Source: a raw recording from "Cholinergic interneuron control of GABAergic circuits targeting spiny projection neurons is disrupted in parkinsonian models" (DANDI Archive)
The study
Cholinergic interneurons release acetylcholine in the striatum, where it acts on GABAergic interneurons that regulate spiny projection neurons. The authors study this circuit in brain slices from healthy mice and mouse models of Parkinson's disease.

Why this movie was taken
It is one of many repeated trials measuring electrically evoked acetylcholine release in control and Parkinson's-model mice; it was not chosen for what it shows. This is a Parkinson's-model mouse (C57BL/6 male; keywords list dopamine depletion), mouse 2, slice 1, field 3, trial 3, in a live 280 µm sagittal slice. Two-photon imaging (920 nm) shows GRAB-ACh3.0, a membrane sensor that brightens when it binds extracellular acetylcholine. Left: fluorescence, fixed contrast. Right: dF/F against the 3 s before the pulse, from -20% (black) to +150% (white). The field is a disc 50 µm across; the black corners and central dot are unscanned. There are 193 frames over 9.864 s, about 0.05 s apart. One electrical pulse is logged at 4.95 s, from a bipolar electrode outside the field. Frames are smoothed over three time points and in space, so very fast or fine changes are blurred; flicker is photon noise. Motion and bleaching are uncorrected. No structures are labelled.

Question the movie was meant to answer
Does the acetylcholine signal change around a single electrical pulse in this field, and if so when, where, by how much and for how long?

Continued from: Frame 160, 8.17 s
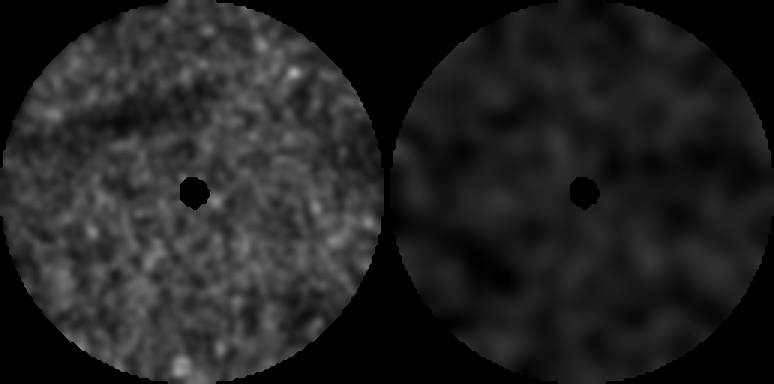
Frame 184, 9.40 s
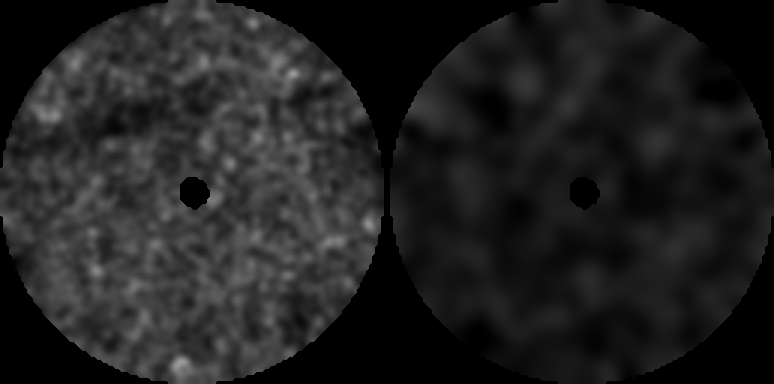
The neuropil shows no new release: acetylcholine stays near its pre-pulse level to 9.40 s, almost 4.5 s after the pulse. GRAB-ACh3.0 lies about 3.5% below zero dF/F, with little further change since 8.17 s. Slow bleaching would explain that offset as well as lower tonic release, so it is not evidence that the cholinergic axons have paused. A faint patch at the upper-left rim at 9.40 s was absent at 9.20 s; with no later sample to follow it, it cannot be separated from the noisy edge flicker seen before.

The cholinergic axons therefore show one detectable population release in this trial, locked to the pulse: field-wide, peaking near 120% in the centre and just under 100% averaged over the field, within about 0.1 s, and decaying with a time constant near 0.2 s. The tissue shift that came with the pulse has almost gone, at about 0.05 µm. These axons can still release acetylcholine synchronously in this Parkinson's-model slice, but whether more or less than in controls cannot be judged from one trial.

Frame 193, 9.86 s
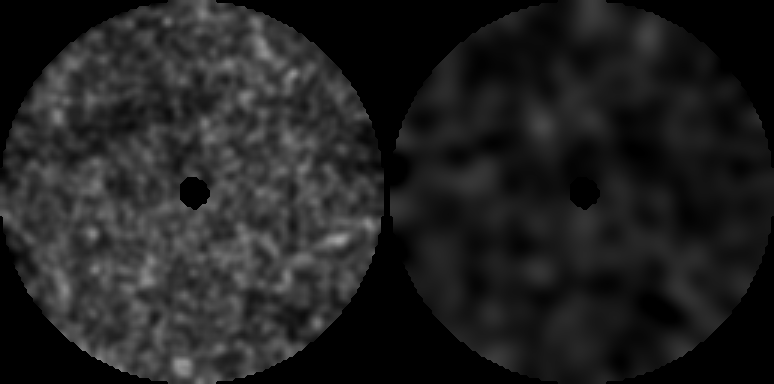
The neuropil did not visibly change: acetylcholine stays near its pre-pulse level until recording ends, 4.9 s after the pulse. GRAB-ACh3.0 lies about 4% below zero dF/F, evenly across the field, which bleaching could still explain. Later samples now settle the upper-left rim patch left open in the last note: it fades by about 9.56 s, so it does not support lasting release.

Faint spots at the lower edge of the sensor-poor band between 9.66 and 9.86 s look like one recurring site, but they are two neighbouring places that brighten in turn. Neither exceeds the brightest noise patch seen in most resting frames, about 20-30 points above the field. I would not call them release. The tissue is back within about 0.05 µm of where it lay before the pulse.

The cholinergic axons therefore show no synchronous rebound or resolved pause after the evoked volley. Release and acetylcholinesterase hydrolysis have probably returned to their earlier balance, though near-silent axons would look the same.

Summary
In striatum, cholinergic interneuron axons release acetylcholine, acetylcholinesterase hydrolyses it, and GRAB-ACh3.0 reports what reaches sensor-bearing membranes. Until 4.83 s the neuropil showed no population release, though sparse or tonic release could be hidden in noise or the baseline. The sensor signal sank evenly by about 8 points over the first 2-3 s, as bleaching would.

Around the 4.95 s pulse, the axons released acetylcholine across the patch. In the inner neuropil the sensor rose to about 30% dF/F at 4.88 s (smoothing pulls the onset early), 90% at 4.93 s and 120% at 4.98 s. The rim peaked one sample later, at about 100%, probably because the scan ran inward; other fields in the study show the same order. The tissue also shifted by about 0.4 µm with the pulse and took seconds to return.

Clearance began centrally by 5.03 s and everywhere by 5.09 s. The signal fell to about 62-68% at 5.14 s, 8-14% at 5.55 s and baseline by about 6.0 s. One volley, hydrolysis and sensor unbinding suffice to explain this. No second population release or resolved pause followed. The signal ended about 4% below baseline, which bleaching could explain.

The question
Yes: acetylcholine rises around the single pulse. The frames at 4.88-5.03 s show the rise, peaking at about 120% dF/F centrally and 98% averaged over the field, within roughly 0.1 s. It fills nearly the whole field, somewhat less in the sensor-poor band and in two small patches. The frames at 5.03-5.55 s show decay with a time constant near 0.21 s; half the peak is gone by about 5.2-5.25 s, and baseline returns by about 6.0 s.

The movie answers clearly whether, where and roughly how long. Amplitude and onset are only partly answered, because smoothing blurs them and dF/F is not a concentration. One trial cannot show whether release is altered in the Parkinson's model: two control fields peaked at about 60% and 81%, and fell to 1/e in about 0.7 and 0.26 s, while two other Parkinson's-model fields peaked at about 62% and 95% with 0.26 and 0.31 s. Nor does it show which axons the electrode excited directly.

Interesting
1. The tissue jumps about 0.4 µm with the pulse and drifts back with a time constant near 2 s, ten times slower than acetylcholine clears. Control fields shift too, so it is not a feature of the model. It explains about half of the bright patch beneath the sensor-poor band. Mechanical movement of the slice or electrode, or swelling of active tissue, could cause it. Confidence: high that it is real, low on cause. Test: image an inert fluorophore during the pulse, and repeat with sodium channels blocked.

2. The sensor-poor band responds less even in dF/F, about 75% against 94% beside it once the shift is undone. Two patches with bright baseline fluorescence barely respond. Sparse sensor alone should largely cancel in that ratio. Damping of dim places in the map, nonsensor background, internal sensor, or a soma, vessel or fibre bundle that excludes release could explain the band. Insensitive fluorescence or out-of-plane movement could explain the patches. Confidence: moderate that they are real, low on cause. Test: structural and cholinergic-axon labelling, background subtraction and saturating acetylcholine.

3. Acetylcholine rises nearly uniformly and decays in what looks like a single phase, with no resolved rebound or pause; only the neuropil beside the unscanned core lags, at about 0.3 s. Dense varicosities could give the uniformity. In other slices acetylcholinesterase inhibition prolongs this signal (PMC13449880), but sensor unbinding could set the pace here, and low tonic release could hide a pause. Confidence: moderate overall, low for the lagging patch. Test: averaged trials, graded acetylcholinesterase inhibition, a muscarinic antagonist to define the sensor floor, and interneuron recordings.

